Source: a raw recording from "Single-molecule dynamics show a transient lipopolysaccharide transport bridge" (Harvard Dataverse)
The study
The authors label one Lpt subunit at a time (LptA, B, C, D or E) in bacteria, inferred to be live Escherichia coli, and record single molecules by TIRF, which lights only the cell side next to the coverslip. From general knowledge, these proteins carry LPS from the inner to the outer membrane.

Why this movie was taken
It is one of many recordings made to compare labelled subunits with and without altered Lpt proteins. Grey shows LptB, the cytoplasmic ATPase of the inner-membrane complex (subunit inferred from strain number; tag and dye unknown). Cells carry an arabinose-inducible LptC-LptA fusion; this is the control without arabinose. There is no stimulus. The movie is the first 150 frames of a 400-frame, 41 s recording, 0.10 s apart, 0 to 15.2 s. It is a spot-rich 30.7 µm square crop, enlarged to 0.080 µm per pixel, lightly smoothed and background-subtracted, with fixed contrast (brightest objects saturate) and no bleach or drift correction. Cell outlines are not shown. Spots are diffraction-limited, may vanish by bleaching, blinking or leaving the lit zone, and some may be dye on the glass. Brightness and spot counts cannot be compared between movies.

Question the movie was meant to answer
How do labelled LptB molecules behave over time in cells where the LptC-LptA fusion is not induced, as a reference for induced cells?

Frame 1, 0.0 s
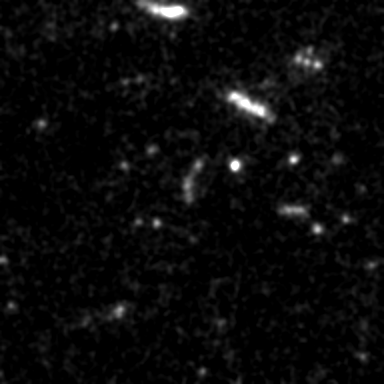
LptB is the cytoplasmic ATPase of the LPS export machine. From other work, an LptB dimer binds LptF and LptG in the inner membrane, and its ATP hydrolysis drives LPS out of that membrane onto LptC. LPS then passes along a periplasmic bridge of LptA to LptD and LptE in the outer membrane. LptB itself never crosses the periplasm, so its motion can report indirectly on the complex it serves. A complex diffusing in the inner membrane should wander, whereas one joined through a bridge to the nearly immobile outer membrane should be held in place. Here the LptC-LptA fusion is not induced, so the movie provides the baseline.

At this first moment LptB is unevenly detected. Several elongated, beaded patches, roughly 2 to 4.5 µm long, match the size of E. coli rods and probably represent cells with many overlapping labelled molecules. They differ greatly in brightness, perhaps through uneven labelling or contact with the glass. Elsewhere, isolated spots could be single LptB molecules or small groups in sparsely labelled cells, or dye on the glass; the brightest compact one may hold several fluorophores. One frame cannot separate tethered from diffusing molecules; the coming seconds test which spots persist in place.

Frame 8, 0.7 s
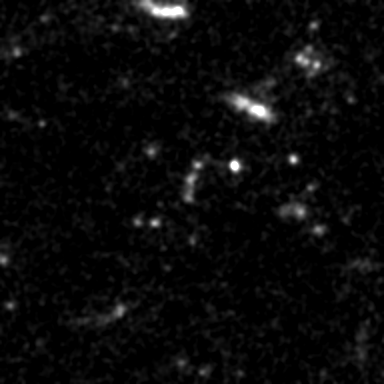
LptB already shows two behaviours within 0.7 s. Some molecules or small groups hold position: the brightest compact spot, its dimmer neighbour and the close pair beyond the curved cell stay in place throughout, although the pair flickers. This is what a complex anchored through a bridge would do, but dye stuck to the glass would look the same.

Inside the rod-like cells, the LptB signal rearranges from frame to frame while each cell stays put. In the bright central cell, a nearly continuous bar becomes two uneven foci, the stronger toward one end, and the short cell below blurs and shifts its peak. Some LptB is therefore probably moving, either with LptFG in the inner membrane or unbound in the cytoplasm, where it would smear within one exposure. Blinking among crowded molecules could also contribute. By contrast, the clustered foci in the neighbouring cell largely keep their arrangement, suggesting that confined and mobile LptB coexist.

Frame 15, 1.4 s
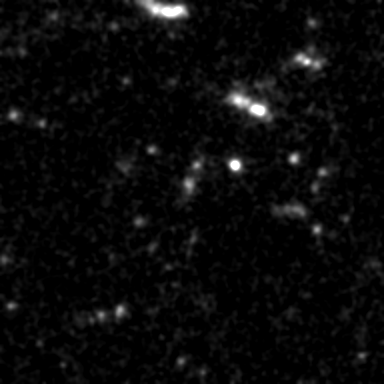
LptB's two behaviours now separate within individual cells. In the bright central cell, one strong focus near an end keeps its place throughout, while the other half repeatedly spreads and condenses. This refines the earlier picture of the whole cell rearranging: part of its LptB is probably confined and part mobile. In the curved cell, the upper focus stays put while the peak below it jumps by up to 0.8 µm between frames. An inner-membrane protein would cover only about 0.2 µm in that time, at the 0.13 µm²/s reported for TatA [PMC4276291]. Free cytoplasmic LptB should blur along the rod instead of leaving a peak, since GFP there moves at 3 to 14 µm²/s [PMC3182251]. Different molecules pausing or lighting in turn therefore fit best.

One member of the close pair dims by 0.8 s and is gone from 0.9 s onward, while its partner remains. Vanishing without travelling suggests bleaching or a long blink, though release of LptB cannot be excluded. The brightest compact spot stays fixed, which still fits either an anchored cluster or material on the glass; it saturates, so its steadiness cannot be judged.

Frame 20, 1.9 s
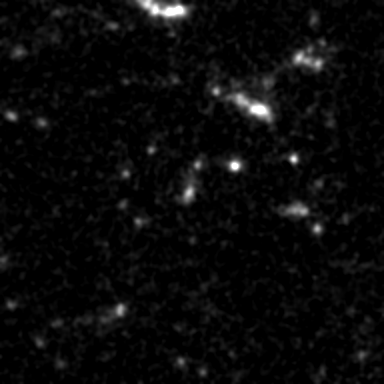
LptB now shows possible arrivals, losses and travel alongside its stable pool. A new focus appears just beyond the dimmer end of the bright central cell, roughly in line with its long axis. It is distinct by 1.7 s and holds position through 1.9 s. It could be a moving LptB captured by LptFG, a label leaving a dark state, or one entering the lit zone. Three frames of immobility are too few to show bridge anchoring.

In the curved cell, the lower LptB peak shifts by about 0.6 µm, mostly by 1.7 s, then stays near its new place while the upper focus remains fixed. This looks more like a brief move followed by confinement than continuous free cytoplasmic diffusion, though a switch between molecules would look similar. Right of the compact spots lie two foci about 1.3 µm apart, probably in one sparsely labelled cell (the sparse cell). The farther one drops out at 1.8 s. The nearer one, still until 1.2 s, has by 1.9 s moved about 0.7 µm toward its partner's place, mostly in steps of 0.1 to 0.3 µm. Such gradual travel is what LptB riding with LptFG in the inner membrane should show.

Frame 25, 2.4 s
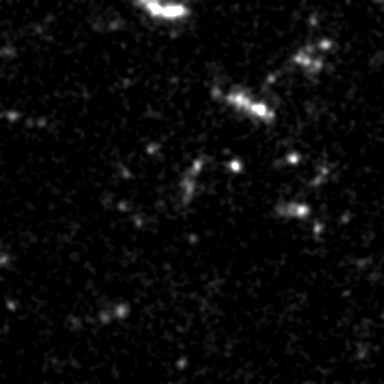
LptB in the curved cell does not stay settled. Its lower focus weakens and spreads from 2.0 s, gathers about half a micrometre nearer the fixed upper focus at 2.3 s, then smears again at 2.4 s. This corrects the earlier suggestion of a brief move followed by confinement: any capture there was short-lived, and mobile LptB or several molecules lighting in turn now fits better.

The bright central cell's weaker half condenses at 2.0 s, holds for about three frames and loosens by 2.4 s beside its persistent strong focus. LptB may be pausing transiently on LptFG, though chance overlap of molecules could look the same. The focus beyond that end has dimmed but stayed within about 0.1 µm for about 0.7 s, which strengthens confinement without proving bridge anchoring.

In the sparse cell, the wandering LptB continues to the cell middle at 2.0 s and then drifts back about 0.3 µm. A second focus appears from 2.2 s, about 0.5 µm beyond where the lost partner lay. Because neither sits at its earlier place, LptB moving along one cell explains them better than fixed labels switching on again. A bright focus beside the neighbouring cell's cluster appears only at 2.4 s, too briefly to interpret.

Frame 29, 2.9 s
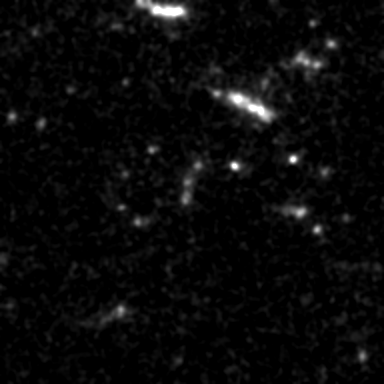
LptB in the bright central cell gives reason to doubt the pool called confined. The weaker half condenses by 2.7 s into a focus about as strong as its partner. By 2.9 s the previously steady focus has stretched toward its cell end, so it may hold several molecules, some mobile. The focus beyond the opposite end has now stayed within about 0.2 µm for about 1.2 s, further supporting confinement.

The focus that appeared beside the neighbouring cluster persists and shifts about 0.5 µm outward, mostly by 2.6 s. If it is one molecule, this restrained motion fits LptB carried by LptFG in the inner membrane better than free cytoplasmic LptB, though one path is weak evidence.

The brightest compact spot has lost at least a quarter of its light since about 2.2 s without moving. A partial loss in place fits one label bleaching or darkening among several, so it is probably a small cluster.

In the cell toward the lower left, LptB smears from a fixed focus into a tail, together about 4 µm long. Mobile molecules spreading through a rod would explain this.

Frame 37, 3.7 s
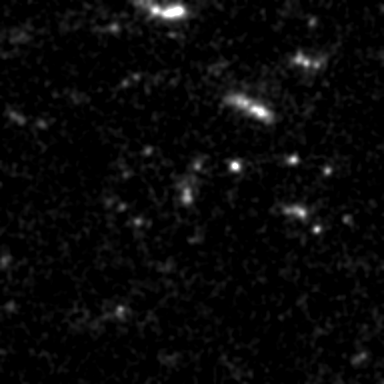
LptB in the bright central cell again separates into a persistent focus and a looser pool. The strong focus that had stretched at 2.9 s is compact again by 3.2 s and stays near its place, while the focus in the other half disperses from 3.2 s into a broad, dimmer band. This softens the last note's doubt: probably a confined core with some mobile LptB passing over it, though crowding still hides individual molecules.

The focus beyond that cell's end drops out at 3.4 s, from near full strength within one frame, after about 1.6 s of near immobility. Bleaching or a dark state would end it this way, so this is a minimum dwell and not a measured release of LptB from LptFG. The focus beside the neighbouring cluster is also lost by about 3.3 s.

In the sparse cell, one focus moves about 0.7 µm along the rod between 3.1 and 3.7 s, staying compact and visible in every frame. This traceable path fits LptB diffusing with LptFG, and is far too slow for free cytoplasmic LptB. In the short cell, LptB smears into a bar at 3.3 s, then regathers toward one end by 3.7 s, consistent with brief pauses among mobile molecules.

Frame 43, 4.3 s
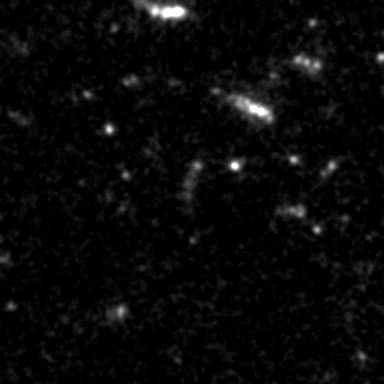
LptB in the curved cell gives the clearest contrast yet between held and mobile molecules. Its lower focus loosens from 3.8 s and is nearly gone by 4.0 s, and from 4.1 s a faint, even smear fills the cell below the upper focus, which stays put. Several LptB molecules moving within each exposure would blur like this, probably unbound in the cytoplasm, although defocus or overlapping dim molecules could contribute. The short cell repeats the pattern, with a focus sharpening at one end at 3.8 s, weakening, then spreading into a bar by 4.2 s.

The surviving member of the close pair beyond the curved cell, in place since the start, disappears between 4.2 and 4.3 s. Sudden loss in place fits bleaching or a dark state, so its 4.2 s is a minimum dwell. In the sparse cell, two foci are separate from 4.0 s and the farther one drifts about 0.5 µm outward by 4.3 s, so at least two LptB molecules or complexes move there.

A faint focus returns beyond the bright central cell's dimmer end from 4.1 s, close to where one was lost. A dark state or renewed occupancy of that site is therefore plausible, making permanent bleaching less certain. Another focus, at the field's edge, appears by 3.9 s and then holds position.

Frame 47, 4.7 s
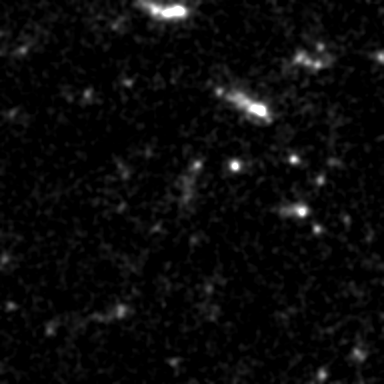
LptB continues to alternate between brief focusing and spreading, with some sites lit repeatedly. In the short cell it stays a smeared bar until 4.6 s, then sharpens at 4.7 s at one end, the same end as before. Recurrence there suggests a favoured site, perhaps where LptFG is held, or simply the pole where mobile LptB turns back.

In the sparse cell, two foci about 1.4 µm apart are both present from 4.4 to 4.7 s. The farther one continues outward and fades while the nearer one strengthens, so this is not one LptB jumping between sites. Two molecules moving separately in the membrane fit better.

The focus beyond the bright central cell's dimmer end is absent at 4.5 s and sharp by 4.7 s, about 0.3 µm nearer the cell than at 4.3 s. Fixed foci jitter by only about 0.05 µm, so a different LptB, or one that moved before settling, is more likely than the same fixed dye blinking. The isolated focus left of the curved cell lasted only about 0.3 s, so it gives no evidence of stable binding.

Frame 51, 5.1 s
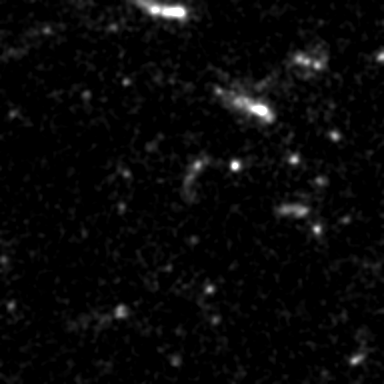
LptB returns to a mainly mobile state in the short cell. The end focus seen at 4.7 s weakens by 4.8 s, and from 4.9 s an even bar about 2.5 µm long replaces it. If the recurring end is a binding site for LptFG complexes, occupancy there is brief, so the pole where free LptB turns back remains just as plausible.

The curved cell shows a similar split: its upper focus holds while the signal below gathers weakly at the far end at 4.8 to 4.9 s, then thins into an arc, as rapidly moving LptB would.

Slower, traceable motion appears in sparser cells. Toward the lower right, a compact focus travels about 0.8 µm along its cell between 4.6 and 5.1 s, at a pace that suits LptB carried in the inner membrane. In the sparse cell, the farther focus fades by 5.0 s while the nearer one stays. A separate focus lights fully at 5.0 s about 2 µm beyond that cell's outer site and remains at 5.1 s; its onset within one frame favours a dye turning on or entering the lit zone.

The bright central cell keeps its strong focus and the one beyond its dimmer end.

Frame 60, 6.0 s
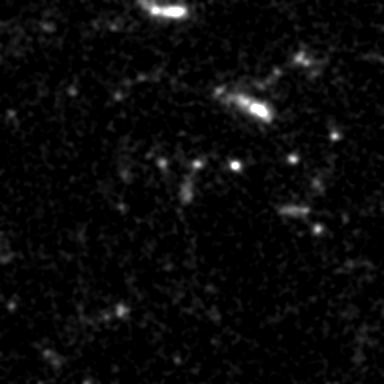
LptB keeps its mobile pool spread out in two cells, while held foci beside or within others begin to drop out. In the short cell it stays a bar throughout, favouring one side only at 5.4 to 5.5 s. In the curved cell it remains a smear below the fixed upper focus, though more concentrated at the far end by 6.0 s. Such prolonged blurring still suits unbound or weakly held LptB moving within each exposure.

The focus at the field's edge dims by 5.7 s and is then lost, after nearly 2 s in place. In the neighbouring cluster, one of three foci shifts about 0.5 µm and blurs by 5.9 s as it fades, while the other two hold. Bleaching in place could explain the first loss; the second looks more like LptB becoming mobile.

The sparse cell's LptB, which wandered until about 4.5 s, now stays within a few tenths of a micrometre for over 1 s. This could be a mobile complex captured for a time, perhaps by a bridge, though it remains looser than truly fixed foci. The focus that lit beyond it at 5.0 s has held for about 1 s. The bright central cell's end focus persists with flicker.

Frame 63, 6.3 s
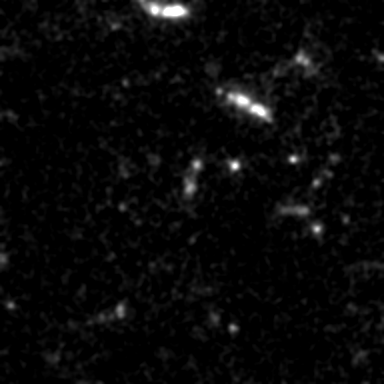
LptB at the site beyond the sparse cell is lost while a second molecule appears briefly inside it. The outlying focus dims in place at 6.1 s and is gone by 6.2 s, about 1.1 s after appearing at 5.0 s. In the sparse cell, the restrained focus was there throughout, and another lies about 1.2 µm along the rod from it from 6.1 to 6.3 s. These need not be connected: no path links them to the lost focus, and bleaching or blinking of one label would explain its loss. The focus at the field's edge relights at 6.2 s in its old place, which argues for a dark state over bleaching there.

In the bright central cell, the weaker half condenses from a broad band into a focus nearly matching its partner by 6.3 s. It has done this before, so the pool probably pauses repeatedly, although chance overlap remains possible. In the curved cell, LptB thins to an arc at 6.2 s, then gathers closer to the fixed upper focus, again suggesting mobility. The short cell remains a bar.

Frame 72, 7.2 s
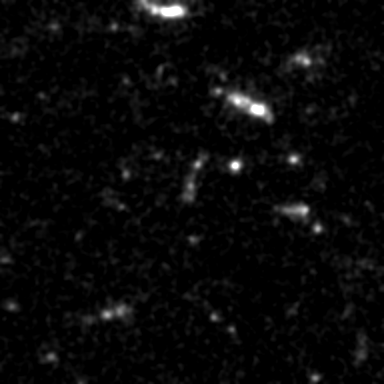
LptB in the lower-left cell now gathers and spreads again, as a mixed held and mobile pool would. Its tail fades until one compact focus remains at 6.7 s. By 6.9 s a second focus lies about 1 µm along the cell, and by 7.2 s the signal is a beaded band nearly 3 µm long. LptB leaving a held cluster could produce this, but the original focus persists, so other labels lighting up or entering the lit zone fit equally well.

The bright central cell's weaker half stays condensed for about 0.4 s, then loosens into a band from 6.9 s while the strong focus holds. This repeats the pattern of brief gathering beside a persistent core. The curved cell's lower LptB is more settled than before, keeping a loose focus about 2 µm below the fixed upper one from 6.3 s, within a fainter arc.

In the sparse cell, the farther focus is gone by 6.4 s, but the nearer one stays until about 7.1 s before fading. It has kept within about 0.15 µm of its mean position since 4.5 s, which is slower than its earlier wandering but looser than fixed foci. LptB may have been captured for over 2 s and then bleached, darkened or moved out of the lit zone.

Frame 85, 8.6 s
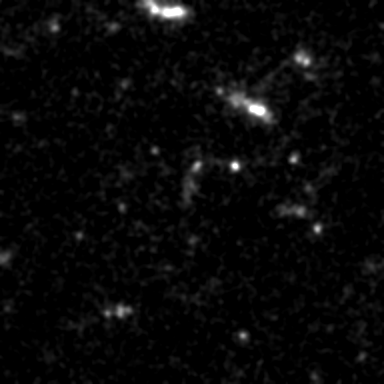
LptB in the lower-left cell occupies a second site beside a lasting one. The original focus keeps its place and strength throughout. The focus about 1 µm along the cell dims by 7.4 s, returns at 7.7 s and is steady from 8.3 s. At 7.4 and 8.0 s, when that second site is weak, a streak runs from the original focus along the cell; by 8.6 s a short beaded cluster remains. Mobile LptB sweeping past a held site and pausing at the next would do this, as would a blinking label over a mobile pool.

The bright central cell's core stays fixed while its weaker half redistributes, gathering toward its outer end at 8.2 s and dispersing into a dim cloud by 8.6 s. In the curved cell, LptB repeats the contrast between a held upper focus and a transient gathering below it at 8.4 s. The short cell loses its end bias after 8.0 s and dims, which redistribution plus bleaching or blinking could explain.

In the sparse cell, LptB brightens again at 7.5 to 7.8 s where it had been restrained, then travels about 1 µm toward the cell's near end by 8.6 s, in small steps. If it is the same molecule, a captured complex has become free to diffuse again.

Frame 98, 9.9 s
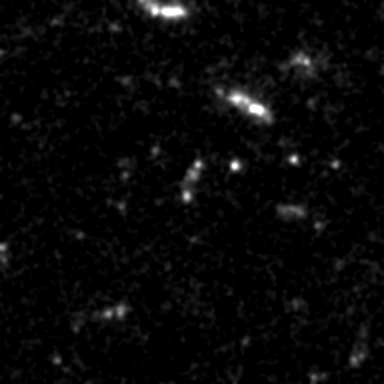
LptB's mobile pool keeps gathering briefly, often at cell ends. In the short cell it concentrates into a strong focus at one end at 9.1 to 9.2 s, but by 9.5 s an even bar has returned. In the curved cell, LptB gathers low in the cell at 9.2 s, then beside the upper focus from 9.3 to 9.7 s, where the two merge into one elongated bright patch. By 9.9 s a sharp focus marks the far end and another lies between. Compact peaks that persist for several frames suit membrane-bound LptB better than free LptB, which should blur, and at least two molecules are needed beside the upper focus.

The compact spot beyond the short cell's favoured end drops abruptly at 9.6 s after more than 9 s in place, leaving a faint signal about 0.3 µm away. Bleaching, blinking or release could each end so long a hold.

In the bright central cell, the weaker half condenses from 9.2 s and remains bright through 9.9 s, longer than the earlier 0.4 s episode, while the core holds. This allows slower LptB exchange there, though crowding hides individuals.

Toward the lower right, a faint focus gives way by 9.9 s to a rod-like smear about 3 µm long, probably LptB in another cell.

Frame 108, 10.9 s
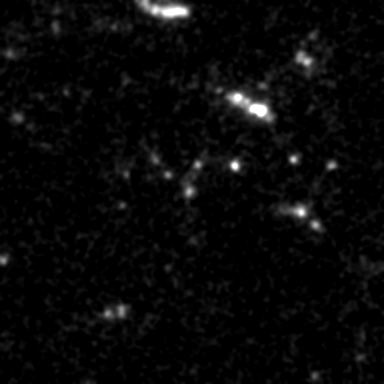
LptB in the lower-right cell passes from a spread state to a held one. The smear seen at 9.9 s gives way by 10.1 s to one compact focus at its lower end, which stays within a few tenths of a micrometre, is brightest at 10.6 s, and has dimmed strongly by 10.9 s. Mobile LptB captured by LptFG for roughly 0.6 s would look like this, but so would one label outlasting others that bleached. The abrupt dimming could be release or a dark state, so this is not a measured dwell.

The short cell again shows brief gathering: its bar leans toward one end, evens out at 10.4 s, then sharpens into an end focus at 10.9 s. The compact spot beyond that end, lost at 9.6 s, is bright in its old place at 10.6 s and by 10.9 s has shifted about 0.4 µm. Its return argues against permanent bleaching. The shift suggests LptB loosely held in a membrane, if one molecule made it, and makes fixed dye on the glass less likely.

In the bright central cell, the weaker half loosens from 10.2 s and regathers by 10.9 s, so its longer condensation was also temporary. The core holds.

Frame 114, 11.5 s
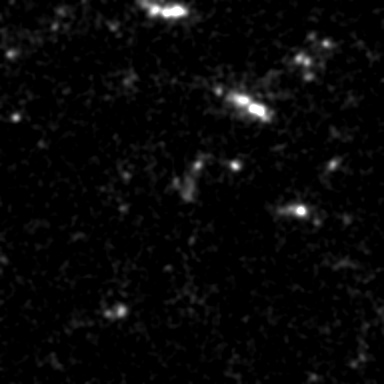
LptB drops out of long-held foci over this interval, and the way it does so hints at how many labels they carry. The brightest compact spot dims in place between 11.2 and 11.3 s and stays dimmer through 11.5 s. A partial, abrupt loss fits bleaching or blinking of one label among several, supporting the earlier guess of a multi-fluorophore object, without showing whether it sits in a cell or on the glass. A dimmer compact spot about 5 µm away is lost by 11.1 s without a visible path.

The mobile pool behaves as before. In the curved cell, the lower focus dissolves into a smear by 11.2 s below the fixed upper focus. In the bright central cell, the weaker half spreads by 11.1 s and regathers by 11.5 s slightly nearer the core. The short cell's end focus weakens, then sharpens again at 11.4 s at the same end, favouring a recurrent pausing site or pole.

Beside the neighbouring cluster, a focus appears at 11.1 s and remains nearby, perhaps a newly captured or unmasked LptB.

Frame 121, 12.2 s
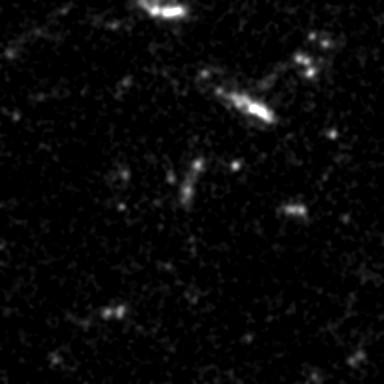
LptB in the short cell abruptly leaves its favoured end, then briefly returns. The strong focus at 11.5 s has mostly gone one frame later. A dimmer bar follows, a focus reforms at the same end at 11.8 to 12.0 s, and by 12.2 s the bar has two weak peaks. Release into the mobile pool would spread the signal this way, but the bar brightens little to match, so bleaching, a dark state or escape from the lit zone probably contributes.

In the curved cell, LptB gathers at the far end by 11.8 s, is sharpest at 12.0 s and loosens by 12.2 s below the fixed upper focus: another brief pause. The bright central cell's weaker half spreads, regathers farther outward at 12.1 s, then disperses. Its core stays put but extends toward the cell end, again suggesting several molecules.

In the sparse cell, one focus travels about 1 µm along the rod between 11.5 and 12.0 s, visible in every frame, so this is LptB moving at a pace suited to the inner membrane. Meanwhile the outlying site lights at 11.8 s within about 0.1 µm of where it shone from 5.0 to 6.1 s, and then holds. Reoccupation of one site or a long dark state fits that better than a chance arrival.

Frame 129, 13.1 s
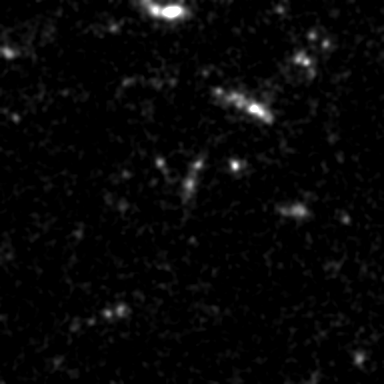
LptB in the bright central cell now shows that its held core is not one unit. The extension toward the cell end separates into its own focus at 12.6 s, then thins by 13.0 s while the core beside it stays fixed. A few LptB molecules probably move away from or bleach next to a confined group. The weaker half remains a loose band, so its LptB does not regather this time.

In the sparse cell, the LptB that had been travelling now lingers near one place from about 12.3 to 12.9 s, with a fainter focus about 2 µm farther along the rod. Both coexist with the outlying focus, so at least three separate labels are present. The outlying focus itself holds for about 1.2 s and is nearly lost by 13.1 s. In the neighbouring cluster, one focus fades from 12.5 s and reappears at 13.0 s about 0.3 µm away before dimming again, more like restrained motion than a label blinking exactly in place.

In the curved cell, the gathering below the upper focus has drifted about 0.8 µm toward it since 11.9 s, with blurred moments between. That slow approach suits membrane-bound LptB. The short cell remains a bar with a shifting bias.

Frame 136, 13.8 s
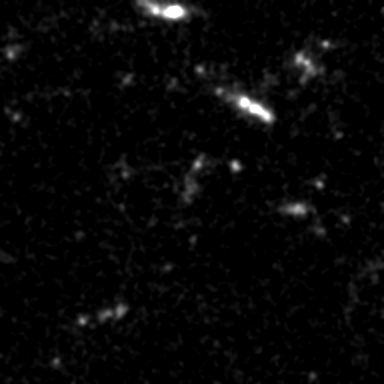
LptB in the bright central cell regathers, so the loose state at 13.1 s was temporary. The signal extending from the core toward the cell end strengthens from 13.6 s, and by 13.8 s a sharp focus has formed about 1 µm to the core's other side. LptB returning to nearby sites could explain both, as could labels leaving dark states; the end site's recovery makes permanent bleaching less likely for its earlier thinning. The core stays fixed throughout.

The curved cell does the opposite: its lower focus breaks into beads by 13.5 s, then becomes a dim, even smear from 13.6 s below the held upper focus, as mobile LptB would. In the short cell, the end-biased signal evens into a dim bar by 13.6 to 13.7 s and regathers at 13.8 s. Beyond that end, the site of the lost compact spot flashes at 13.6 s, about 0.1 µm from its original place, so the site can still be lit.

In the lower-left cell, a focus strengthens about 2 µm beyond the pair at 13.5 s and holds through 13.8 s. This is possible capture by LptFG, but blinking fits too.

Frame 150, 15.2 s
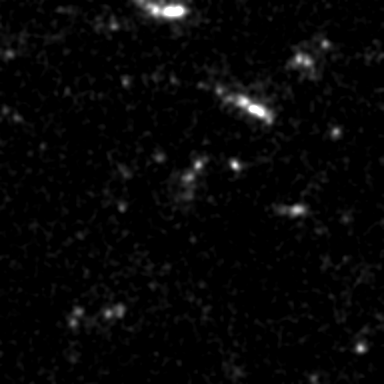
LptB closes the movie in the same mixed state, with local exchange around longer-held sites. In the bright central cell, the sharp focus beside the core disperses by 14.3 s and partly regathers from 15.0 s. The signal toward the cell end thins from 14.7 s, yet the core holds. The curved cell's lower LptB sweeps from streak to arc, then gathers near the fixed upper focus at 15.2 s. The short cell again refocuses at its favoured end.

In the lower-left cell, the focus that settled by 13.8 s stays within about 0.1 µm until 14.7 s, then moves about 0.6 µm by 15.1 s. A second focus about 1 µm from it, clear from about 14.1 s, wanders more. LptB held briefly by LptFG or a bridge and then freed would look like this, though a handover between labels is possible. A new focus at the lower right holds from 14.1 s with almost no movement. The outlying site beyond the sparse cell lights from 14.1 to 14.6 s and again at 15.2 s, and the close pair's lost member relights near its old place from 13.9 to 14.6 s; both favour blinking or renewed occupancy.

Without induction, LptB thus probably includes held and mobile pools; bridge anchoring remains unproven.

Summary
LptB is the cytoplasmic ATPase of the LPS exporter. From other work, it binds LptFG in the inner membrane and powers LPS passage across the LptA bridge to the outer membrane [PMC9972910], so a bridged complex should hold its LptB in place. Without fusion induction, LptB was held, slowly wandering or blurred, sometimes within one cell. The curved cell kept an upper focus within about 0.05 µm from 0 to 15.2 s, while the LptB below it alternated between smears (4.1 to 4.3, 13.6 s) and brief foci (9.9, 12.0 s). The clearest mobile LptB was in a sparsely labelled cell beside the compact spots: compact foci travelled along a rod about 3.5 µm long in small steps (1.2 to 2.0, 3.1 to 3.7, 7.8 to 8.6, 11.5 to 12.0 s). The crowded, saturated central cell kept a core whose neighbouring signal gathered and dispersed. In the short cell, LptB focused repeatedly at one end (4.7, 9.2, 10.9, 15.2 s). Several held spots vanished in place, one after 11 s, by bleaching, blinking or release. Total light fell by roughly a quarter, as bleaching would cause; the mixture of behaviours showed no other trend.

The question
The movie answers this partly. It shows persistent LptB sites lasting the full 15.2 s (curved cell and lower-left cell), LptB that wanders at roughly 0.1 to 0.2 µm²/s along the cell, and a blurred signal that rearranges within tenths of a second (4.1 to 4.3, 13.5 to 13.8 s). The wandering rate is close to that of another inner-membrane protein, TatA, at 0.13 µm²/s [PMC4276291], and far below cytoplasmic GFP at 3 to 14 µm²/s [PMC3182251]. The likeliest reading is therefore a held pool, a pool diffusing with LptFG, and perhaps a faster cytoplasmic pool. The movie cannot give their proportions or true dwell times, because crowding, blinking and bleaching hide individual molecules. Some fixed spots may be dye on the glass; in two comparable uninduced recordings with cell outlines, most persistent spots lay in or near cells, but a few did not. It does not show that held LptB is bridge-anchored, nor what induction changes.

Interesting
First, LptB in the sparse cell seems to switch state. A focus stays within about 0.15 µm from 4.5 to 7.1 s, where LptB had moved freely before, and a focus then leaves the same place from 7.8 s. This could be a bridge forming and breaking. I am confident of the motion and less so that one molecule did all of it. Two-colour imaging of LptB with LptD or LptA, at low labelling, would test it.

Second, a focus beyond the bright central cell's dimmer end appears at 1.7 s, drops out at 3.4 s, flickers at 4.1 to 4.3 s, and from 4.7 s stays to the end, over 10 s, at a spot 0.2 to 0.3 µm from the first. The offset exceeds the jitter of fixed foci, so a new LptB, or one that moved before settling, is more likely than a single fixed blinking dye. Step counting and fixed-cell blinking controls would help.

Third, LptB in the short cell gathers mostly at one end, and the rest of the bar does not dim when it does. LptB arriving from outside the lit zone, or a label leaving a dark state, would do this, whereas simple regathering of the visible bar would not. I am confident of the bias, not its cause. Cell outlines and LptB unable to bind LptFG would help.

